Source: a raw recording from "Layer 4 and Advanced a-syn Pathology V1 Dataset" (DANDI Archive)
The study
Mice had alpha-synuclein preformed fibrils, which seed Lewy-like aggregates, injected into primary visual cortex (V1), and neuronal calcium was imaged there in vivo months later.

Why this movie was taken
It is one of many recordings made to follow V1 activity after injection, with spontaneous and visual stimulation runs. This is a spontaneous run (spont01) in live Scnn1a-Cre:GCaMP8s mouse 1095, 3 months after injection; the file does not say whether it got fibrils or was a control. Two-photon imaging of GCaMP8s, mainly in layer 4 excitatory neurons; it brightens when they fire and does not label aggregates. Left: fluorescence, fixed contrast. Right: rise above baseline (dF/F against each pixel's 30th percentile in this clip), black 0% to white +51%; fine speckle is noise and embossed edges are tissue motion. Clip 0 to 59.6 s, 150 frames, each averaging 4 raw frames taken at 10 per second (raw frames 1481-2080 of 3000), so faster events are blurred. Frames were rigidly aligned, resized and smoothed; bleaching was not corrected. Spatial scale is not recorded; the view may be rotated or mirrored. No stimulus is listed. The clip was not chosen for its content and may be uneventful.

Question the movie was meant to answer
Which cells, if any, change in brightness without a listed stimulus, when, where, and how much together?

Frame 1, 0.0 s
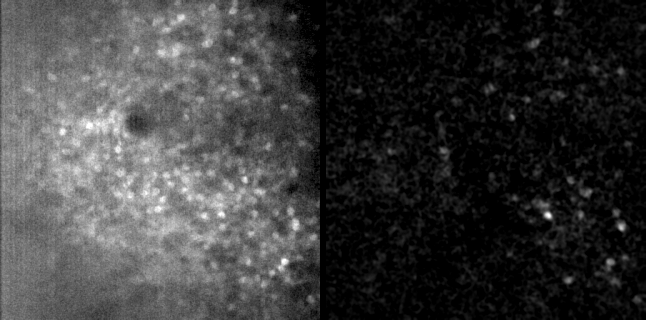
Layer 4 excitatory neurons of mouse primary visual cortex fill this plane, seen as small GCaMP8s-bright somata in a haze of labelled dendrites and axons. These cells normally receive visual input from the thalamus, excite one another and pass activity on to layer 2/3, while local inhibitory neurons, unlabelled here, keep their firing sparse. When a neuron spikes, calcium enters through voltage-gated channels and binds GCaMP8s, which brightens and then dims as calcium is cleared. The round dark gap among the cells is probably a blood vessel running through the plane.

With no stimulus listed, the recording asks what the circuit does on its own, through recurrent and ongoing thalamic drive. Seeded alpha-synuclein could disturb that balance, but whether this mouse received fibrils is unknown and GCaMP8s would not show aggregates.

At this moment the network is mostly quiet. Two somata, well away from the vessel, stand clearly above their own baselines, with several weaker ones scattered around them, while most cells bright in raw fluorescence show little rise; their brightness probably reflects indicator level or resting calcium. The active cells share one region, but a single 0.4 s average cannot show whether they fired together or are caught at different stages of decay.

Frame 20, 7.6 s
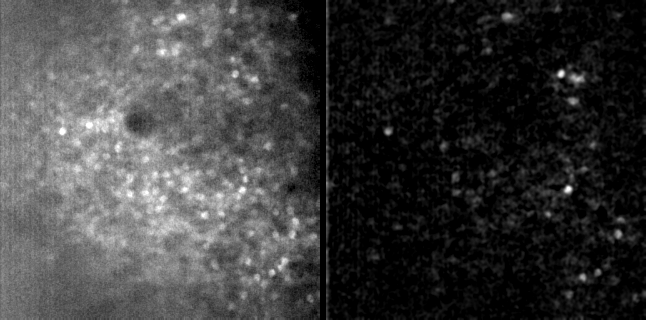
Layer 4 activity passes among small, changing sets of neurons, with no field-wide synchronous event. Already at 0.8 s a neuron at the opposite edge and a pair of close neighbours are up together. The brightest cell at the start fades unevenly over several seconds; a soma farther from the vessel flares at 2.4 s, stays strong to about 4.8 s and falls back by 6.0 s. In mouse brain GCaMP8s has a half-decay near 0.2 s [PMC10060165], so signals this long mean continued or repeated firing. The opposite-edge neuron rises, dims and peaks again at 5.2 s, so it fired at least twice.

A cluster beyond the vessel peaks at 4.8 s and a soma beside the vessel follows at 5.2 s, then both weaken. By 7.6 s a different group is up: the same two close neighbours from 0.8 s, which had also risen singly in between, are active together again, along with scattered distant cells. Their repeated pairing fits shared thalamic or recurrent input, although two coincidences could be chance.

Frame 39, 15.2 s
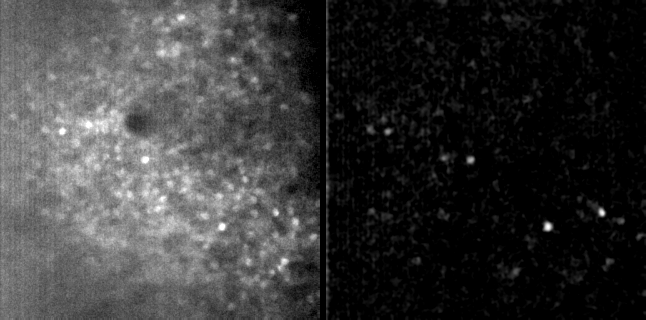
Layer 4 enters a more active spell from about 9 s, in which a few neurons fire repeatedly while others join briefly. The cells active at 7.6 s have mostly dimmed by 8.8 s, when one soma below the vessel leads. A short chain among the dense somata rises next; its main member, the same cell that was brightest at the start of the clip, peaks at 9.6 s. By 10.0 s its immediate neighbour has overtaken it, and three widely separated neurons are strongly up: one far to the side of the vessel, one just below it and this deeper one. The chain largely fades by 11.2 s.

The neuron just below the vessel falls to about half by 12.8 s and climbs again to 14.0 s, so it fired anew; the deeper one dips only slightly before strengthening with it. This repeated pairing across distance suggests shared thalamic or recurrent drive, though two coincidences could be chance. The side neuron stays bright from 10.0 to 14.0 s, implying sustained or repeated spiking, then drops by 15.2 s as calcium clears. Other cells, one beside the vessel at 11.2 s and another by 12.4 s, join later, so recruitment is staggered and most of the population stays quiet.

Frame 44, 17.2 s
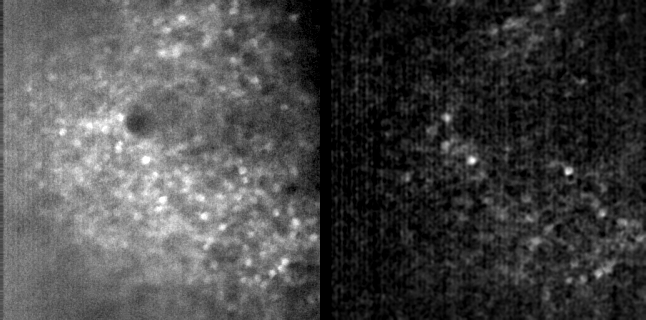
Layer 4 activity moves from a fading set of cells to a new one, and the step at 17.2 s is the first hint of a broader rise. The neuron deep among the dense somata, strongest at 15.2 s, dims over about 2 s, as does the cell far to the side of the vessel, consistent with spiking tailing off and calcium clearing. Meanwhile the far edge takes over: an edge neuron, weakly up before, climbs from 15.6 s to a peak near 16.0 s beside a neighbour that was already active, and another soma below flares at 16.4 s and is weak by 16.8 s.

At 17.2 s the neuron just below the vessel brightens again, and a distant soma flares with it, joined by cells beside the vessel. The distant soma sits next to a different neuron that had risen weakly at 16.0 s, so even close neighbours take separate turns. The haze between somata also lifts, by about 6 to 9% in cell-rich tissue but only about 1% in the cell-poor margin, as expected if firing fills labelled dendrites and axons with calcium. Striping and a shifted image edge point to tissue movement, however, so the haze remains only suggestive.

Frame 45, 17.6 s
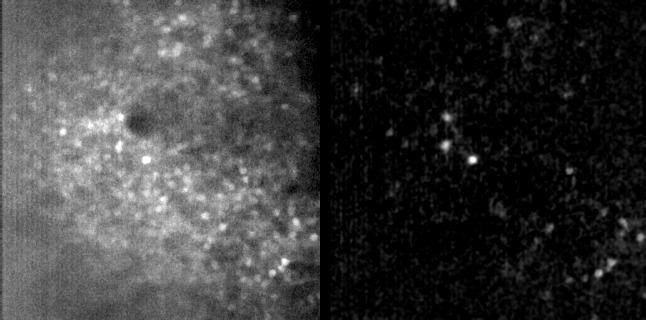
The rise now narrows to a few individual layer 4 neurons, not a network-wide event. The neuron just below the vessel brightens further and the lower of two cells beside the vessel strengthens, so both probably kept spiking, since calcium would otherwise be falling. The distant soma that was up with them at 17.2 s drops sharply within 0.4 s. That fits a brief burst ending while its apparent partner continues, so any shared drive did not hold the two together, although tissue movement could have exaggerated the drop.

In the far corner, two neighbouring somata stay active and a few cells at the nearby edge are up, making a second local group while most of the population remains quiet.

The lift between cells vanishes within this step, along with much of the striping. Because the lift had been confined to cell-rich tissue and was nearly absent from the cell-poor margin, a uniform signal offset does not explain it. A brief rise of calcium in local dendrites and axons remains possible, with movement as the main alternative.

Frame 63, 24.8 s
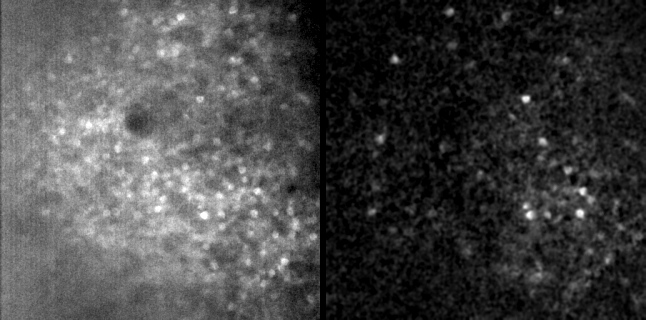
Layer 4 passes through a field-wide lull, then recruits its most compact local group so far. The neurons beside and below the vessel stay up at 18.8 s but are nearly back to baseline by 21.2 s, so their sustained firing has ended. From 19.6 to 20.8 s signal falls by up to 12 to 15% among the dense somata but by about 6% in cell-poor tissue, while one deep soma and a vessel-side cell still stand out. A fall that follows the labelled tissue is not a uniform offset. It fits a pause in population firing that lowers calcium in dendrites and axons, whose signal is coherent over hundreds of micrometres in V1 layer 2/3 [PMC5519560]; a brief loss of excitation light could look similar, because steady somata dim in proportion.

A soma in the sparse region beyond the vessel brightens from 21.6 s, flares at 22.4 s and then stays moderately active. At 23.2 s a neuron beside the earlier corner pair fires, fading from 23.6 s.

By 24.8 s, several neighbours among the dense somata are up together. Two of them had risen weakly together at 21.2 s and then faded, which strengthens the case for shared thalamic or recurrent input. The haze rises most around the active cells, so local dendritic and axonal calcium is plausible.

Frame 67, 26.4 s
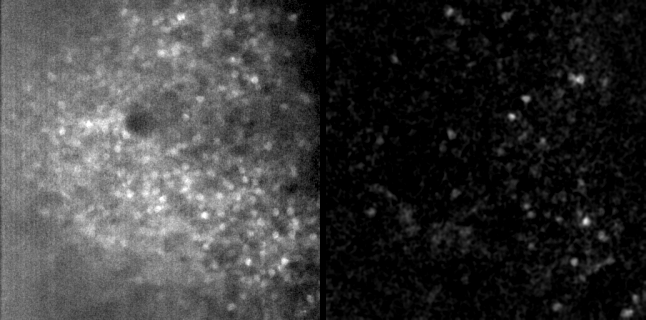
The compact layer 4 group breaks up within about 1.6 s, its members fading on different schedules. One soma at its outer side drops sharply by 25.2 s, while the upper cell of the close pair brightens, so it probably kept spiking as its neighbour stayed high. The pair and another bright soma then dim together through 25.6 and 26.0 s, as calcium is cleared. Any shared input therefore recruited them loosely rather than locking their spikes.

Activity passes to other cells: one nearer the vessel flares at 25.6 s, and an immediate neighbour of the fading soma rises at 26.0 s and leads at 26.4 s. The soma in the sparse region beyond the vessel, active since about 21.6 s, brightens again at 26.0 s; nearly 5 s of signal implies repeated firing. Other cells join at 26.4 s.

The haze around the group falls by 25.2 s to about a third of its 24.8 s level, while cell-poor tissue hardly changes at either time. It was therefore local, which favours calcium in nearby dendrites and axons over a signal offset. A thin streak appearing at 26.0 s near a dimming soma could be a dendrite, but a focus shift could also produce it.

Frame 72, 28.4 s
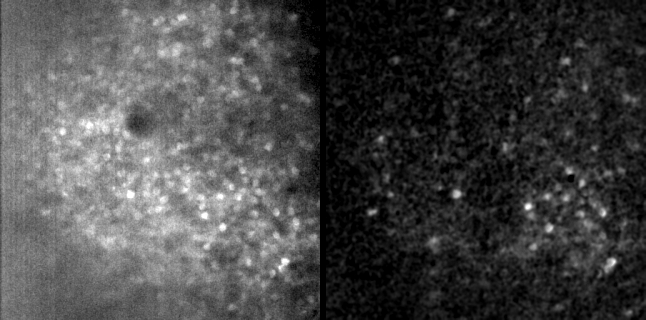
Layer 4 now reactivates part of its earlier local group, 2.4 s after it first came up. At 26.8 s the dense region is nearly quiet, its earlier leader fading; by 27.2 s about seven neighbouring neurons are up together, led by the same close pair as at 24.8 s. At least two other members of that group return with them. The same cells stay bright at 27.6 s although the surrounding haze vanishes, so their somatic rises are not just a signal offset. Onset within one 0.4 s step and reuse of members suggest a shared burst of thalamic or recurrent input reaching partly the same cells, though firing order inside that step is lost.

The group then loosens. By 28.0 s one of the pair dims while its partner stays high, a soma below them flares, and more cells nearby join. A neuron below the vessel, well outside the group, rises at 28.0 s and strengthens by 28.4 s, as does one toward the corner. Activity may be spreading, or separate cells may share a slower drive. A dark spot beside a bright one suggests slight tissue movement, so the weaker late rises there are less secure.

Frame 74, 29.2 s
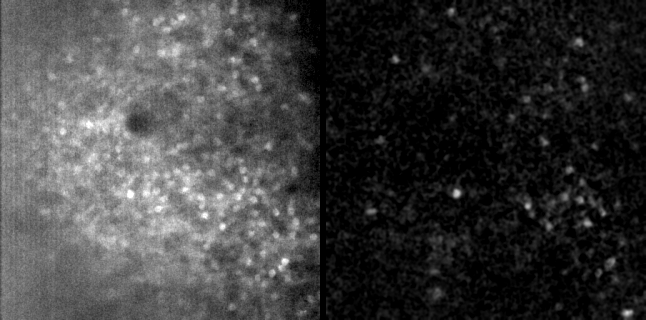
The large local group in layer 4 is winding down, with its members again fading on different schedules. The two somata that led at 28.4 s, one from the close pair and the one that flared below it, have dimmed by 28.8 s, most simply because their firing slowed and calcium is being cleared. Meanwhile the outer-side neuron that led at 26.4 s, only weakly up at the 27.2 s onset, flares again and then weakens by 29.2 s. It was therefore not a new recruit but a recently active cell firing a fresh burst out of step with the rest. By 29.2 s most of the group is up only weakly.

The neuron below the vessel stays bright throughout. It therefore probably kept spiking, and the group's fading is not just a loss of overall signal. A soma at the extreme corner flares at 28.8 s and remains up, as does another far off in the upper tissue. These scattered cells fit separate firing or a slower shared drive better than an orderly spreading wave.

The soma beside the earlier dark spot stays up as that spot fades, so its rise is probably partly real calcium rather than movement alone.

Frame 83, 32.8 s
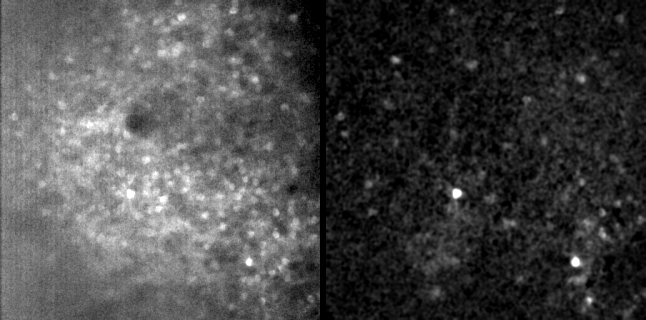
Layer 4 lets its large local group run down one cell at a time, then a widely separated pair becomes strongly active. The outer-side soma that flared at 28.8 s dims, then rises again to a new peak by 30.0 to 30.4 s, with a second group cell also up, and fades by 32.0 s. It has now fired at least three bursts in about 4 s, so it outlasts its neighbours by firing again, not by slow clearance. Others join only briefly. Several cells toward the corner rise at 31.2 s, then one below the vessel and one within the group at 31.6 s, both weak by 32.0 s. This turnover suggests scattered, loosely driven spiking rather than another shared burst, although slight field-wide darkening exaggerates the 32.0 s lull.

The neuron further below the vessel decays almost to baseline by 32.0 s, so its calcium is largely cleared. It is up again at 32.4 s and by 32.8 s is brighter than before, which implies a fresh burst. A soma toward the corner follows the same two steps while most cells between them stay low. Shared input or coincidence could explain the pairing. Several steady cells also look changed and the haze lifts, so a focus shift may inflate the corner cell's rise.

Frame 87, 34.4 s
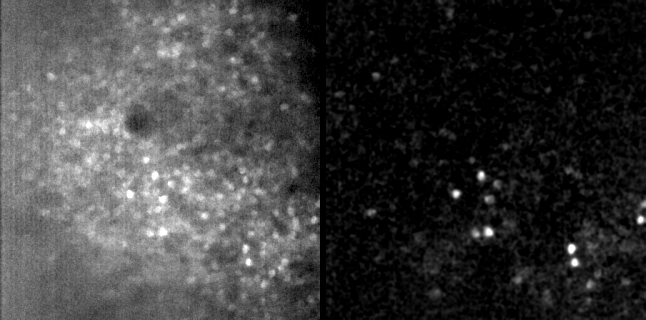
Layer 4 recruits neurons in steps here, first toward the corner and then in a new local group below the vessel. An edge cell rises by 33.2 s and strengthens at 33.6 s, when a soma directly beside the active corner neuron flares. By 34.0 s about five cells among the dense somata come up together, three strongly and the others weakly. They remain up at 34.4 s although the surrounding signal darkens, so their calcium rises are probably real.

Synaptic transmission takes milliseconds, so gaps of about 0.4 s do not fit a direct relay from cell to cell. A slow fluctuation in thalamic or recurrent drive, with cells reaching threshold at different times, is more likely, but independent bursts are possible.

The neuron below the vessel dims slowly, perhaps with a few further spikes. The corner cell I suspected of a focus artefact stays bright for 1.6 s as the haze comes and goes, so it was probably truly firing.

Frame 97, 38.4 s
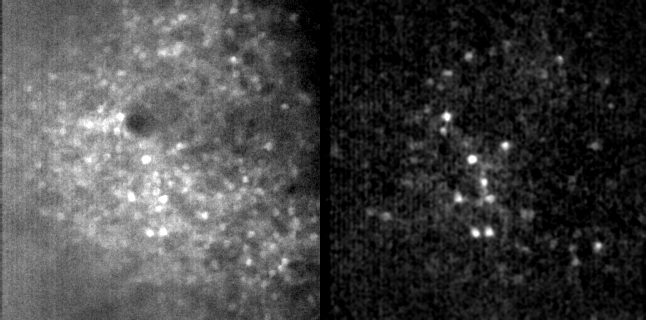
Layer 4 lets its local group run down, then recruits a larger one that reaches up to the vessel. A weak group member becomes the brightest by 35.2 s as several neighbours dim, so it probably fired late. The corner pair fades over about 2 s, consistent with calcium clearing, perhaps slowed by a few further spikes. The lull at 37.2 s is partly exaggerated by movement or focus change, since the somata also blur and one corner cell partly recovers at 37.6 s.

One lower neuron is up by 37.6 s; by 38.4 s its partner and about seven others, from the vessel wall into the dense somata, are active. The lower pair and the late-firing cell take part again, but other sites seem slightly displaced, so adjacent neurons may have replaced earlier members. Cells beside and just below the vessel also rise together, as at 17.2 s. Partial reuse suggests shared recurrent or thalamic drive with variable membership; the haze is again ambiguous.

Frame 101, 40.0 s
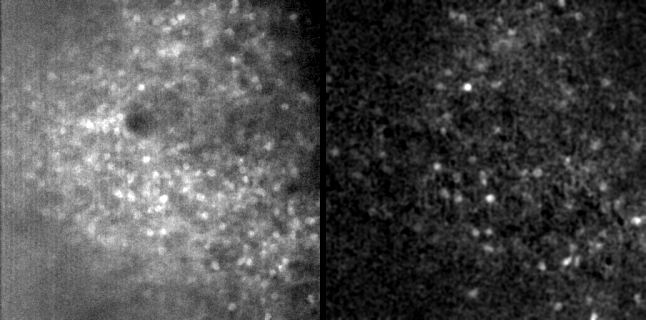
Layer 4 winds down its vessel-to-dense-region group, then shows its broadest, mostly weak co-activity so far. The cells at and just below the vessel wall, the lower pair and a corner neuron stay bright through 39.2 s, then fade together over the next second or so, consistent with a common drive ending and calcium clearing. The match is imperfect: one soma to the side drops by 38.8 s, and another within the group stays high at 40.0 s, so it probably kept spiking. A neuron at the field's border nearly doubles its brightness within one step at 38.8 s and decays over the next second, as after an intense burst.

As the group fades, a neuron above the vessel, faint at 39.2 s, flares by 39.6 s and stays strong. At 40.0 s a far-edge cell lights, and 36 of 186 followed somata stand more than 10% above their surroundings, against a usual ten or so. The haze rises with them by 5 to 10% in cell-rich tissue, most in the upper part where it began at 39.2 s, and by about 2% in cell-poor tissue. That spread fits a brief, weak, shared increase in firing. Paired dark and bright spots show that movement contributes, so individual weak rises remain insecure.

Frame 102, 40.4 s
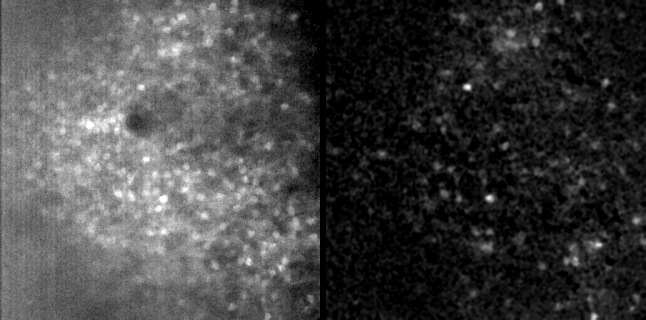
Layer 4 is returning to sparse firing here, with two well-separated neurons outlasting the rest. The cell above the vessel and the one among the dense somata stay bright while the surrounding signal falls. The dense-region cell has now been up for more than a second, so continued spiking is likely. The lower pair and two modestly active neighbours dim with the background, consistent with calcium clearing. The edge neuron that lit at 40.0 s is already much weaker, which fits a brief burst, although the darkening exaggerates its fall.

The widespread weak rises lessen within 0.4 s, but many remain once the fallen haze is allowed for: 22 somata still stand more than 10% above their surroundings, down from 36. So movement explains only part of them. In the upper tissue a diffuse patch that has been building since about 39.2 s persists, and two nearby somata begin to brighten together. A patch lasting several frames fits calcium in local dendrites and axons better than a momentary focus shift.

Toward the corner, one soma brightens as a nearby active cell weakens, perhaps new firing, but a thin process also appears there, so this switch is only tentative.

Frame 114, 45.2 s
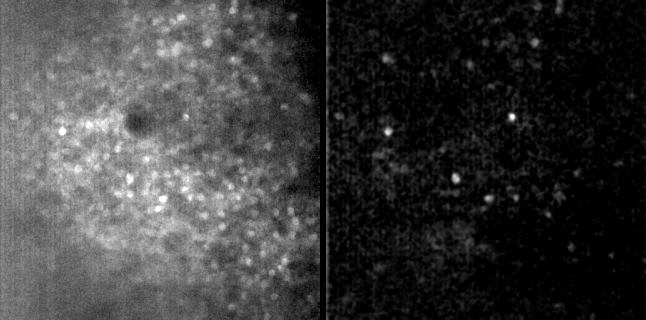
Layer 4 falls into a lull around 42 to 43 s, then restarts with a few widely spaced neurons rather than a compact group. Two neurons in the upper tissue flare together at 40.8 s, the brighter with faint thin processes, probably dendrites filling with calcium during a burst; both decline over the next second. The cell above the vessel and the one in the dense region dim over about 1.6 s, consistent with slowing spikes and calcium clearance. At 42.8 s, the dense-region cell's close neighbour is modestly up while that cell is low, so even adjacent neurons can fire separately.

A soma in the sparse tissue beyond the vessel fires alone at 43.2 s and is weak by 44.0 s. One upper-tissue neuron fires again at 44.4 s, while a cell below the vessel peaks at the centre of a local haze; cell-poor tissue barely changes, so neurite calcium around that cell is more likely than an offset. At 44.8 s the sparse-tissue soma, a dense-region soma and a far-side neuron jump together within one 0.4 s step, although they lie far apart. Shared thalamic or recurrent drive is plausible for this trio, but one coincidence could be chance. By 45.2 s they are still up and the earlier dense-region cell has partly recovered.

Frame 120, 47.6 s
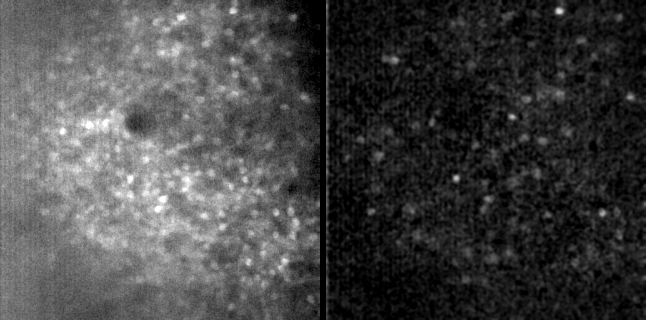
Layer 4 keeps this activity in a few persistent neurons, and no compact group forms. The dense-region soma that rose at 44.8 s strengthens by 45.6 s and stays high until about 46.8 s, so it probably fired a sustained train. A soma beside it rises only weakly and briefly. The cell in the sparse tissue beyond the vessel stays bright over the same period, while the far-side neuron fades gradually. The first two then dim together by 47.6 s even as the surrounding signal lifts, consistent with slowing spikes and calcium clearance. They had risen in the same step, at 44.8 s, and now fade together, which suggests a shared drive lasting over 2 s, although the sparse-tissue cell had also fired alone shortly before.

A neuron at the upper edge strengthens from 46.0 s and outlasts them, though its place at the border makes it sensitive to movement. The earlier dense-region cell stays modestly active throughout, its close neighbour joining weakly near 47.2 s. At 47.6 s a toward-the-corner soma and a far-edge cell appear, but widespread haze and mottling suggest a focus shift, leaving these late rises tentative.

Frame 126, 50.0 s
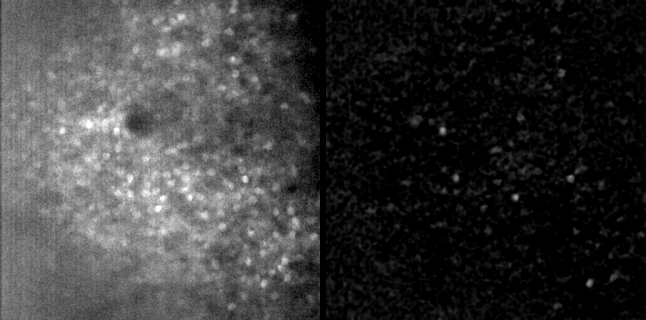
Layer 4 stays sparse, with widely separated neurons firing one after another rather than as a compact group. The upper-edge neuron and the two tentative late cells from 47.6 s fade within about 0.8 s. A soma near the corner then flares abruptly at 48.4 s, stays strong at 48.8 s and declines through 50.0 s, as expected from a burst followed by calcium clearing.

At 48.8 s a dense-region soma joins, and the earlier dense-region cell, which had dimmed, brightens again, so it fired anew. Their overlap may reflect shared input, although local haze lifts too. A neuron beside the vessel wall climbs more gradually, faint at 48.8 s and strongest at 49.6 s, suggesting accumulating spikes; faint streaks near it could be dendrites or noise.

By 50.0 s these cells are dimmer, partly because the field darkens. A soma on the far side of the dense region brightens despite that, so its firing is probably real. Steps of 0.4 s over such distances favour loosely coupled bursts over a direct synaptic relay.

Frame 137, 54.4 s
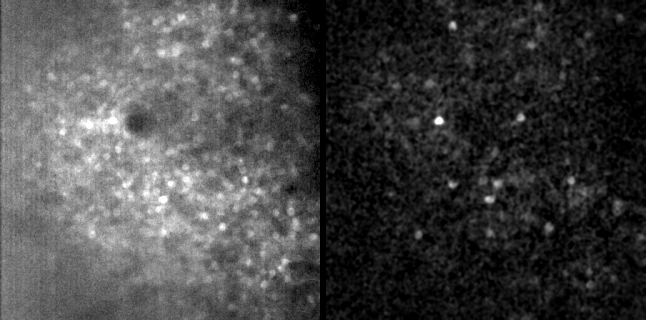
Layer 4 builds a small dense-region group in stages, lets it fade, then shifts its strongest activity to the vessel wall. At 50.4 s two neighbouring neurons rise together beside a cell still active from 48.8 s, as the vessel-side cell fades. By 51.6 s one of the two is strengthening, a third soma flares nearby, and cells farther along the vessel's side and just below it join. These vessel cells are not the ones that fired together at 17.2 and 38.4 s, which stay quiet, so the region is recruited again but through different neurons. At 52.0 s signal falls about 9 to 12% among the dense somata but only about 2% in cell-poor tissue, a dip confined largely to labelled tissue that could be a brief pause in population firing. The leading dense-region cell remains visible through it and outlasts the others to about 53.2 s, suggesting further spikes.

A corner soma becomes prominent at 53.6 s. By 54.4 s a neuron at the vessel wall flares most strongly, probably a high-rate burst. The third dense-region cell brightens again after fading, so it fired anew, and a soma in the sparse tissue beyond the vessel and several distant cells are also up. The haze lifts mainly in cell-rich tissue, so neurite calcium may contribute.

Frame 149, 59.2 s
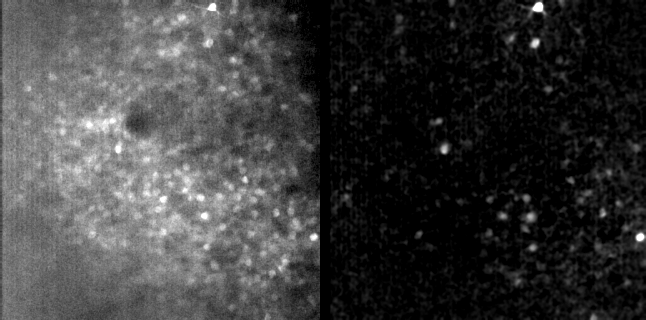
Layer 4 adds a widely spaced set to its vessel-wall cell, passes to a local trio, then ends in an exceptionally strong pair near the upper edge. At 54.8 s a sparse-tissue cell and two dense-region neurons strengthen in one step while the vessel-wall neuron stays high, and an upper-edge cell briefly joins; this overlap, still strong at 55.2 s, fits loose shared drive. Most fade by 56.8 s, but one dense-region neuron persists to 57.6 s and a soma beyond it fires again at 57.2 to 57.6 s. A far-edge neuron climbs from 55.2 s and jumps higher at 58.8 s, implying sustained firing. Elongated somata and streaks at 56.8 and 57.6 s show movement, so weak rises there are insecure.

By 58.4 s, three nearby dense-region neurons and the lower of the two vessel-side cells from 17.6 s are up together. The trio dims by 59.2 s, as after brief bursts, though darkening exaggerates it. Meanwhile the upper-edge neuron flares at 58.8 s, nearly doubling its brightness by 59.2 s, when its neighbour joins; these are the same two cells that flared together at 40.8 s. Several thin processes radiate from the brighter soma, in raw fluorescence too, so an intense burst filling its dendrites with calcium is likely.

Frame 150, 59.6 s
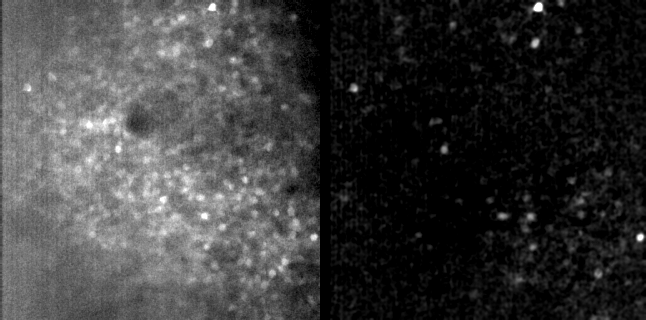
Layer 4 ends the clip in sparse firing, with a few persistent neurons and two late recruits. The brighter upper-edge neuron and the far-edge neuron stay strongly up, so both probably kept spiking. The upper neuron's processes shorten and fade while its soma stays bright. Thin dendrites generally clear calcium faster than somata, so this fits the burst I suggested, though a slight focus shift could also hide them.

The lower vessel-side cell and the brightest of the dense-region trio dim further as calcium clears, while another cell beside them holds. A neuron far to the side of the vessel, faint at 59.2 s, now flares, and a soma toward the corner appears as a weak ring, as expected because GCaMP8 is largely excluded from the nucleus [PMC10060165].

Across the minute, activity came as individual bursts and loose local groups with partly reused members. No strong field-wide burst occurred, but the population did shift as a whole: it was broadly, weakly raised at 40.0 s and lowered across labelled tissue at 19.6 to 20.8 s and 52.0 s, possibly pauses in firing. This cannot show whether fibrils altered the circuit.

